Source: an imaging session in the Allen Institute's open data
# One drop of water rearranges inhibition in visual cortex for a minute

A mouse in the first stage of visual training worked for about four minutes and then mostly stopped. The training program responded by giving her a free drop of water whenever she missed ten trials in a row. Her lapse thus produced a natural experiment: 28 small rewards, each delivered to an idle animal that had gone about 106 seconds without one.

She drank each drop in two or three seconds. The inhibitory neurons of her visual cortex took about a minute to settle. Most were briefly excited. Then some stayed on while others, mainly near the brain's surface, switched off. The fall outlasted the rise and left the population quieter than before. Throughout, the same population kept an almost faultless record of the picture on the screen, whether or not she acted on it.

## The circuit and the experiment

Inhibitory neurons are a minority of cortical cells, and they divide their work. Parvalbumin cells inhibit the cell bodies of excitatory neurons, and somatostatin cells inhibit their dendrites. VIP cells mainly inhibit other inhibitory cells. Neurogliaform cells and their relatives, common in the outermost layer (layer 1), spread slow inhibition over the dendritic tips that receive feedback from other areas. Which inhibitory cells are active therefore matters as much as how many.

In this five-month-old female, inhibitory neurons of all classes carried the calcium indicator jGCaMP8s. A two-photon microscope followed 822 of them for an hour, 10.7 times a second, in eight planes of primary visual cortex. The planes were 400 µm wide and 40 to 305 µm deep, spanning roughly layer 1 to the bottom of layer 2/3. Cells seen in two planes count once. The class of each cell is unknown, so every class name attached to these cells below is a guess. Activity is fluorescence relative to baseline (ΔF/F), and changes are given in percentage points.

The head-fixed, water-restricted mouse stood on a wheel facing a pattern of stripes, or grating. In this protocol the grating is stationary and always on (Garrett and colleagues, eLife, 2020). About every nine seconds it turned through a right angle. A lick within about a second earned 10 µl of water. Free drops were 5 µl and came just after a change.

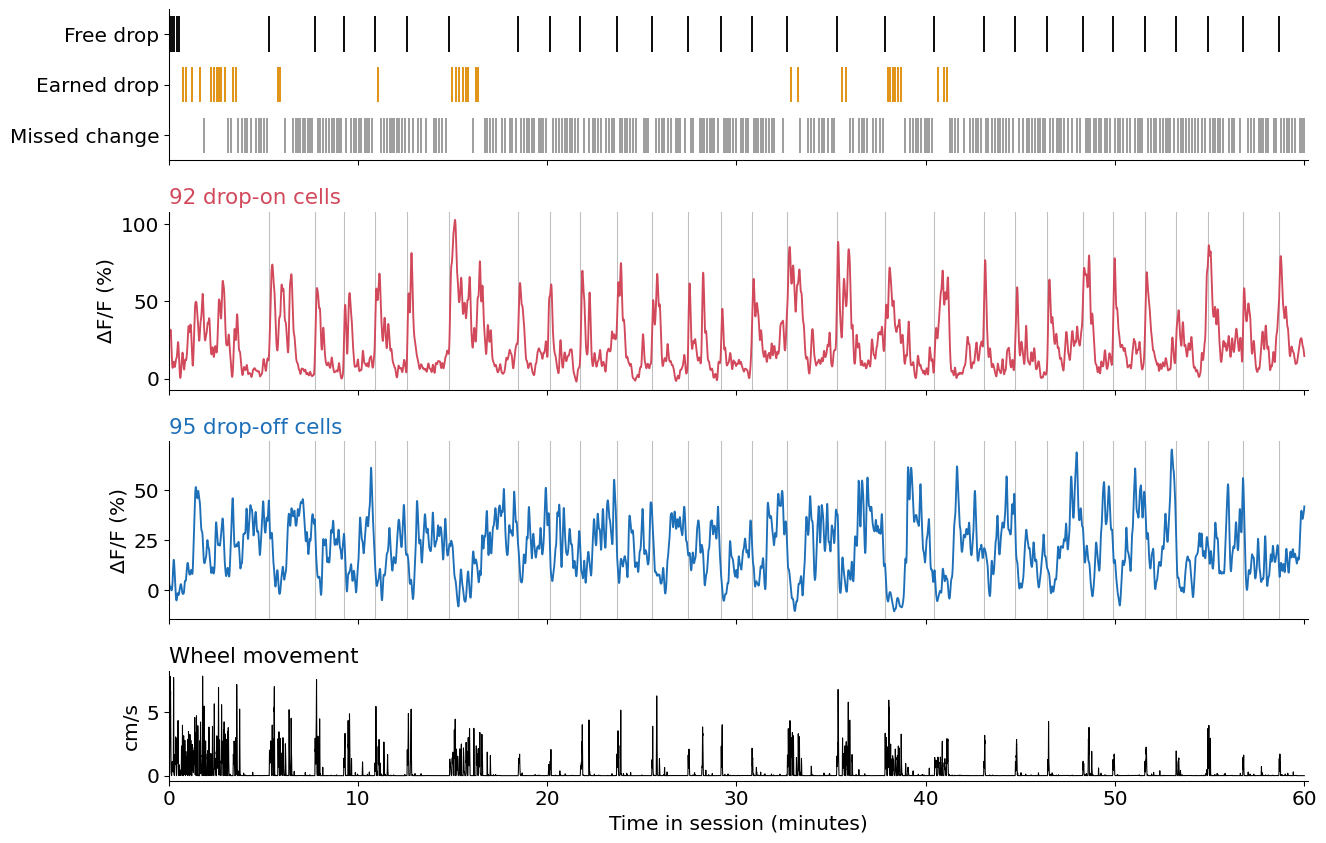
The figure shows the hour, with the two groups of cells described next. Of 362 changes, 36 earned water, 293 were missed and 33 came with a free drop, including five that opened the session. The mouse never ran. The wheel was still 89% of the time and otherwise only rocked.

She did know something of the task. She caught 33 of the 65 changes that came directly after a reward, where her spontaneous licking would have caught about 7%. But her willingness was short-lived. She caught 35 of 112 changes within 30 seconds of a reward, and 1 of 217 after that.

## 1. A drop excites the population, splits it and leaves it quieter

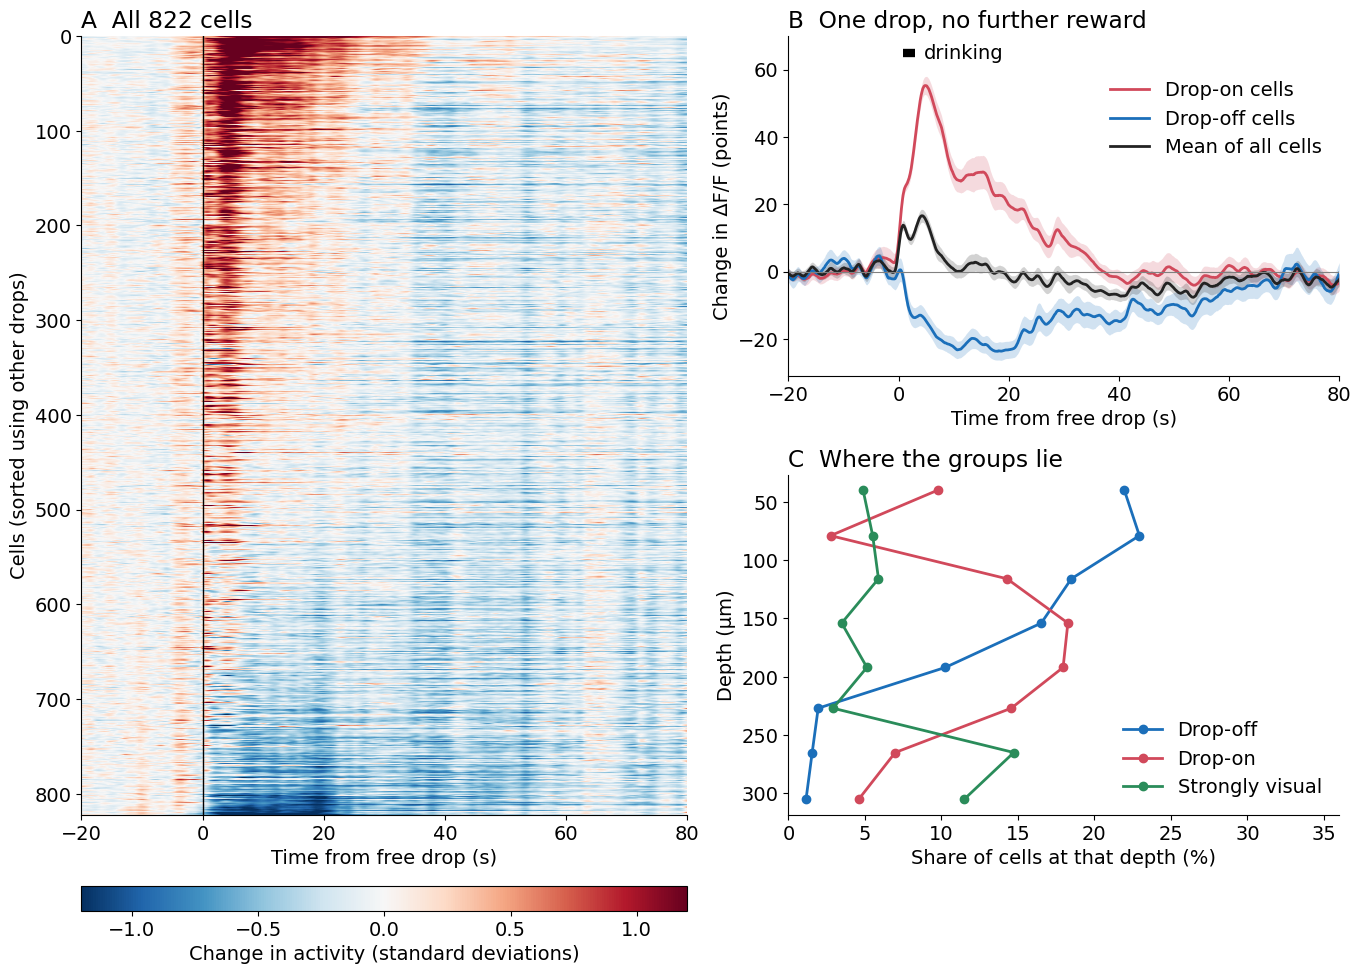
The first reaction to a free drop was broad excitation (panel A). Within about half a second, 363 cells (44%) were more active than after an unrewarded change, and only one was less active. This preceded the first lick, at 0.9 seconds. It coincided with a twitch of the wheel, however, and may be a startle at the water's delivery. Over the first eight seconds the mean of all cells was 11 points up.

Then the population split. From 8 to 25 seconds after the drop, 251 cells were reliably above their earlier level and 251 were reliably below it, 31% each. Randomly chosen moments never produced such a split. For this stretch the two effects cancelled, and the mean of all cells was only 0.7 points from its earlier level, with a standard error of 1.2.

The cells form a continuum, but its ends deserve names. I call the 92 cells that rose by more than half their own standard deviation drop-on cells, and the 95 that fell as far drop-off cells. Even when a given drop played no part in choosing the groups, the first group rose after 27 of the 28 drops and the second fell after all 28.

The two groups kept different time (panel B, the 21 drops with no further reward). Drop-on cells peaked about 52 points up at five seconds, after drinking had usually ended, and were back at baseline by about 35 seconds. Drop-off cells sank by about 23 points between 10 and 20 seconds. They were still half that far down at 50 seconds and recovered after 60 to 70. The last phase was therefore a net fall. From 25 to 60 seconds, 181 cells were reliably down and only 10 up, and the mean of all cells was about 5 points down.

The signal was widespread enough that ten random cells could tell a moment 10 to 15 seconds after a drop from one just before it 83% of the time. Fifty cells reached 91%.

The split belongs to the cells themselves. Uncorrected fluorescence rose 10% in drop-on cells and fell 9% in drop-off cells, while the surrounding mesh of fibres changed by less than 2%. Ongoing movement explains part of the rise but little of the fall. At moments at least five seconds after any lick or wheel movement, drop-on cells were still 13 points up and drop-off cells 18 points down.

Water itself may not be needed. Unrewarded fidgets left no lasting dip on average, but they were typically a small fraction of the size of the movements that followed a drop. The one comparably vigorous bout long after a reward, which included a few dry licks, raised drop-on cells by 57 points and then lowered drop-off cells by about 20.

The probable cause is a wave of arousal, perhaps carried by a transmitter such as acetylcholine that excites some inhibitory types and inhibits others. Every drop also made the mouse move, and no pupil measurements were available, so arousal and reward cannot be separated.

## 2. The two sides of the switch lie at different depths

Drop-off cells crowded toward the surface (panel C). They made up 21% of cells at 40 to 116 µm, 9% at 154 to 227 µm and 1% at 265 to 305 µm. Drop-on cells were commonest in the middle, with shares of 9%, 17% and 6% in the same three bands. Deep cells are harder to image, but both patterns held among the cells with the cleanest signals. Within a plane the two kinds were intermingled, and near neighbours were no more alike than distant cells.

The groups are only partly a seesaw. Long after a reward, their fluctuations were weakly positively correlated (0.17), because nearly the whole network waxes and wanes together. With that shared swing set aside they opposed each other, with a correlation of −0.2 to −0.5 depending on how the swing is measured. Drop-on cells could therefore help to silence drop-off cells. That is unlikely to be the whole explanation, because the fall outlasted the rise by about half a minute.

Other work offers candidates for both. Reward activates most VIP cells across the cortex, and their responses are especially slow in visual cortex (Szadai and colleagues, eLife, 2022). That fits the drop-on cells. Most VIP cells also prefer aroused states, but a layer 1 type of VIP cell and one neurogliaform subtype are more active at rest (Bugeon and colleagues, Nature, 2022). Either could supply the drop-off cells.

My guess is that an idle cortex keeps its uppermost dendrites under steady inhibition, and that a reward lifts part of it for most of a minute. Feedback arriving in layer 1 would then have more influence just after something good has happened. No excitatory cells were recorded, so this remains untested, and Bugeon and colleagues found that rest-preferring types generally send less of their axon to layer 1.

## 3. The switch is not enough to make the mouse work

Drop-on cells stayed active for about as long as the mouse stayed willing to respond, which suggests that they might embody her engagement. Indeed, over all 329 caught and missed changes, the balance between the two groups just beforehand ranked a caught change above a missed one 80% of the time, where chance is 50%. But both the cells and her willingness followed the last reward, and the session argues against the simple form of that idea.

The cells switched after nearly every free drop, yet she caught the next change after only 7 of the 28. She earned her last reward in minute 41. The ten free drops that followed never restarted her, but they still raised drop-on cells by 23 points and lowered drop-off cells by 24, measured at 8 to 25 seconds. The averages for all drops were 29 and 23.

Nor did the balance predict her response when rewards were equally recent. Among the 65 changes directly after a reward, it ranked a caught change above a missed one 41% of the time, not reliably different from chance. Instead both groups were somewhat quieter before the changes she caught, drop-on cells by about 12 points and drop-off cells by about 4. With so few trials that is only a hint.

These cells therefore mainly report that something rousing has happened recently. That state may be needed for work, but it is not enough. The decision to lick probably depends on thirst and on circuits outside visual cortex.

## 4. A missed change excites deep cells and then quiets most of the rest

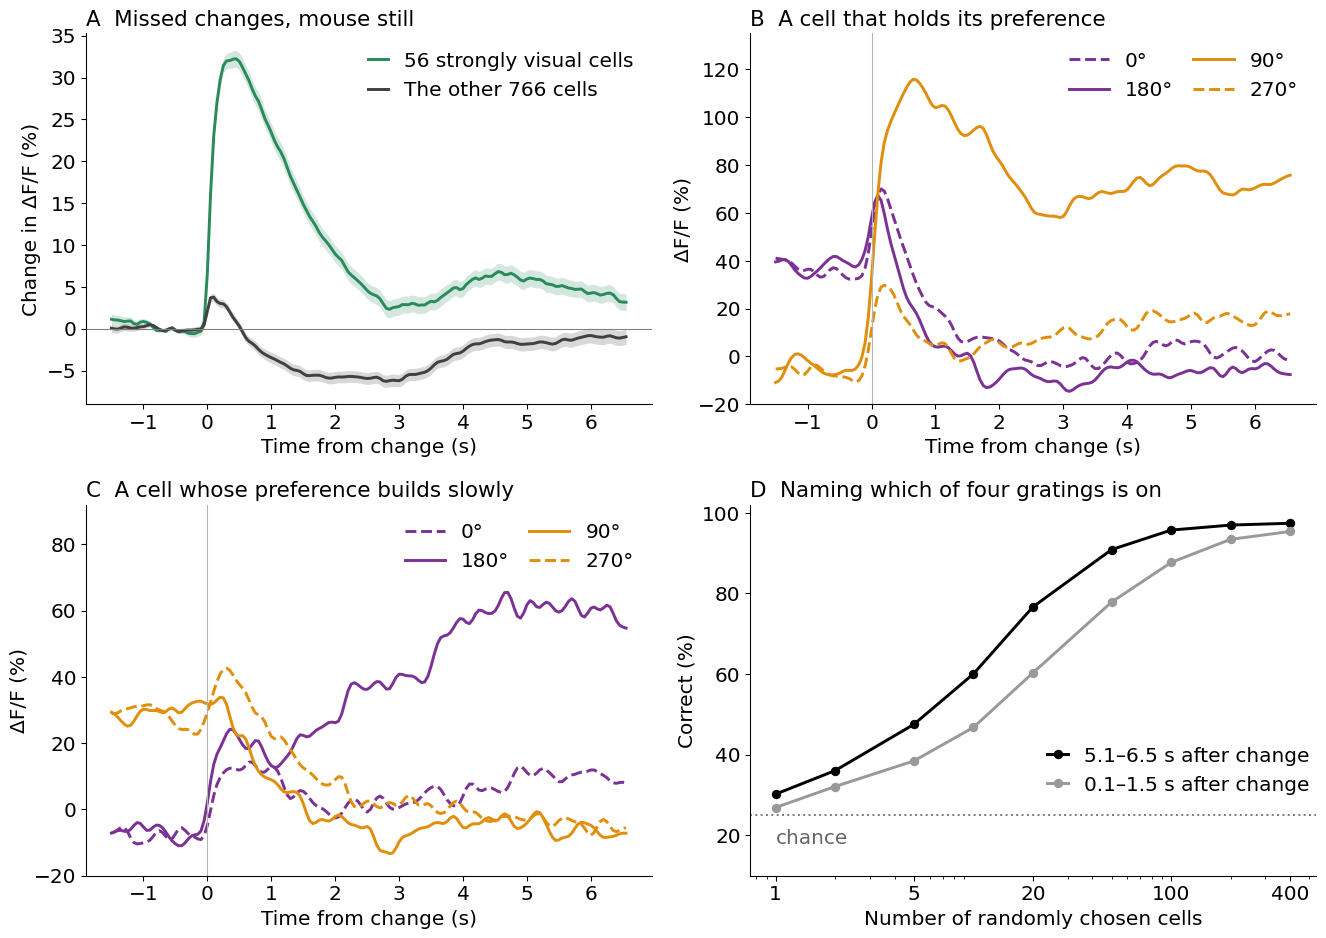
On 249 missed changes the mouse neither licked nor moved appreciably, which exposes the visual response on its own. During the first second, 34% of cells were excited and 36% suppressed. Excitation reached 62% of cells in the two deepest planes but only about a quarter of those above. Suppression ran the other way, from 47% near the surface to 14% at depth.

Fifty-six cells responded strongly, by more than half their standard deviation, and 29 of these lay in the two deepest planes. They peaked 32 points up within about half a second and had lost half of that by 1.5 seconds (panel A). The remaining cells, on average, gave a brief blip and then sank. Between one and three seconds, 68% of all cells were below their earlier level, typically by 7 points. For most inhibitory neurons here, a new picture meant a few seconds of less activity.

Seven of the strongly visual cells also belonged to a drop group, close to the ten expected by chance at their depths. The strongly visual cells responded equally to missed changes soon after a reward and long after one (28 and 29 points), and their combined signal rose on 292 of the 293 misses. Their earliest response was slightly larger on caught changes than on comparable missed ones, 25 points against 21. That early difference was no longer reliable once the fastest licks were set aside. The misses were evidently not failures of the signal to reach visual cortex.

The deep responders are plausibly parvalbumin and somatostatin cells, driven by excitation rising from layer 4. Their output could cause the dip in the others. Somatostatin cells are known to inhibit VIP cells, and high-contrast gratings suppress VIP cells (Millman and colleagues, eLife, 2020). The dip appeared in 75% of drop-on cells and 84% of drop-off cells, but also in most other cells and in the surrounding fibres. A general lull in excitatory drive after the first burst would explain it equally well.

## 5. The cells distinguish gratings that the task treats as the same

The task has two orientations but four gratings, labelled 0°, 90°, 180° and 270°. Turning a stationary grating through 180° keeps its orientation and should only move the light and dark bars. Inhibitory cells are generally weakly tuned for orientation (Bugeon and colleagues), so one might expect them to care even less about that.

They cared just as much. From 4 to 6.5 seconds after a change, 595 cells (72%) distinguished the two versions of at least one orientation. Taken singly, the two same-orientation pairs were told apart by 43% and 55% of cells, and any pair of perpendicular gratings by about 50%. Across the population, two versions of one orientation evoked patterns about as different as those of two perpendicular gratings. The preferences were stable, correlating at about 0.85 between the two halves of the session.

Where a cell distinguished two versions, the typical difference was modest, 10 to 12 points, but some cells were nearly all-or-none. One at 265 µm stayed about 70 points up for the 90° grating and barely sustained any response to the 270° one (panel B). Another at 154 µm took four to five seconds to climb to its plateau for the 180° grating (panel C). Their raised levels before time zero are responses to the preceding grating.

The record lasted while the picture stood still (panel D). On trials not used to train the readout, 20 random cells named the grating 60% of the time just after the change and 77% of the time five to six seconds later. Chance is 25%. Much of that gain may come from the slow build-up and decay of calcium, since with estimated spikes accuracy rose only from 57% to 63%.

At the later time 50 random cells reached 91%, as did the ten best cells. The whole population was right on 288 of 292 missed trials and 34 of 36 caught ones. It was also right for all 35 gratings that stayed on long enough to test at 14 seconds.

The likely source is the excitatory input. Many excitatory neurons respond to light in one small region and dark in the next, so they are sensitive to where a bar falls. An inhibitory cell that draws unevenly on such neurons would inherit that sensitivity, which drifting gratings would average away. The stability of the preferences also suggests that the idle mouse held her eyes fairly steady. Stray light from the screen is an unlikely explanation, because intermingled cells had opposite preferences and some took seconds to express them.

## 6. Almost every cell follows the task, but one keeps its own time

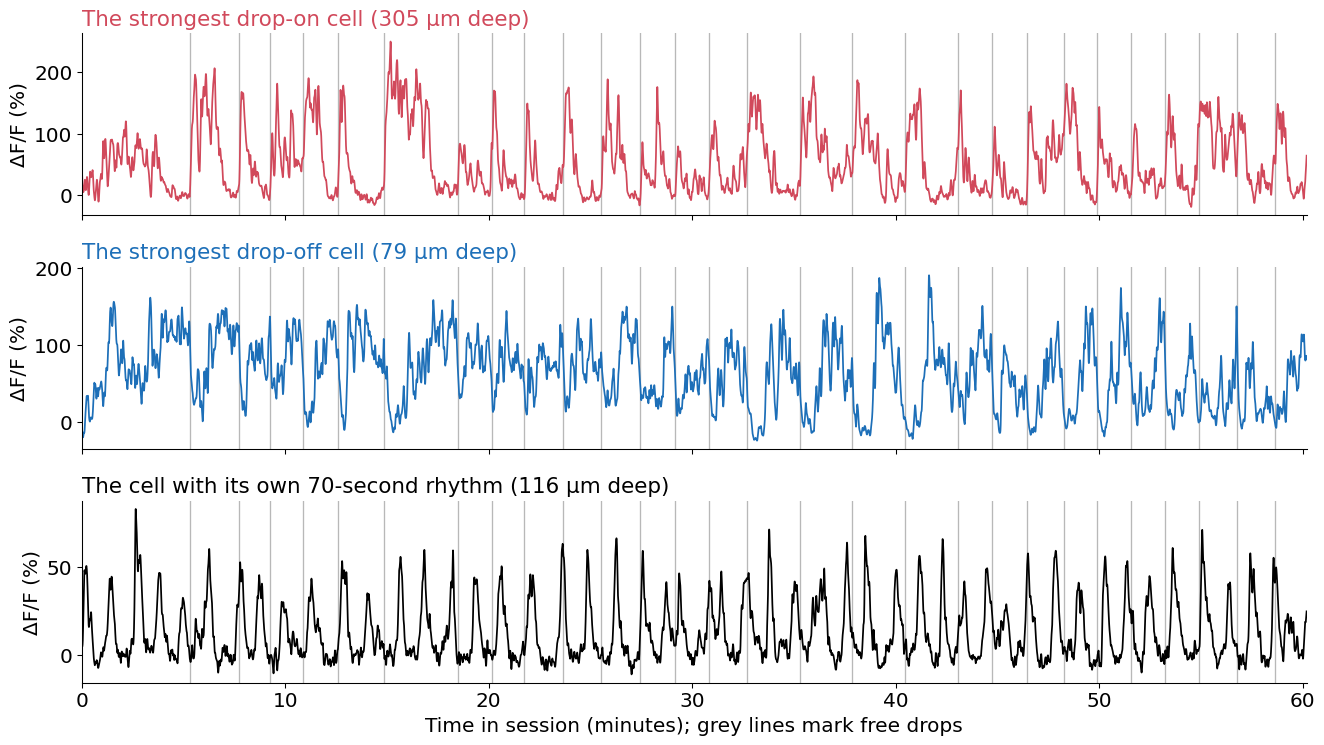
Single cells can show the whole story. The strongest drop-on cell rose by an average of 93 points after free drops, and rose after all 28. It lay at 305 µm, an exception to its group's usual depth. The strongest drop-off cell, at 79 µm, fell after all 28, from an average of 81% ΔF/F to 18%.

Indifferent cells were rare. With hundreds of trials even small effects show, including some shared with surrounding tissue, and 806 of the 822 cells had a detectable relation to the gratings. Only four responded to neither gratings nor drops.

One of those four, at 116 µm, was far from silent. It produced 50 smooth waves of calcium in the hour, each about 20 seconds wide and 45% ΔF/F high. They came a median of 70 seconds apart, with a standard deviation of 13 seconds. Free drops fell at all phases of its cycle, and cycles containing a reward were no different in length from the others (73 and 70 seconds). The surrounding tissue did not share the rhythm, and no other cell correlated with it by more than 0.2.

Minute-scale rhythms have been seen in some visual cortex neurons, without the coordinated sequences found in entorhinal cortex (Gonzalo Cogno and colleagues, Nature, 2023). This cell's isolation suggests a rhythm generated within the cell, perhaps by cyclic release of calcium from internal stores. The waves need not reflect spikes, and the cell could be unhealthy.

## What this session adds

In this one mouse, the inhibitory network carried two messages at once. One was a lasting description of the picture, detailed enough to separate two versions of the same stripes, and its onset was strongest in the deeper cells. The other was a minute-long trace of the last drop of water, or of the arousal it caused. It raised some cells, most often at middle depths, for half a minute, and lowered others, mostly near the surface, for twice as long. Neither message guaranteed a lick. Whether the slow trace helps the animal learn, and whether it shrinks once rewards become routine, would take later sessions to show.

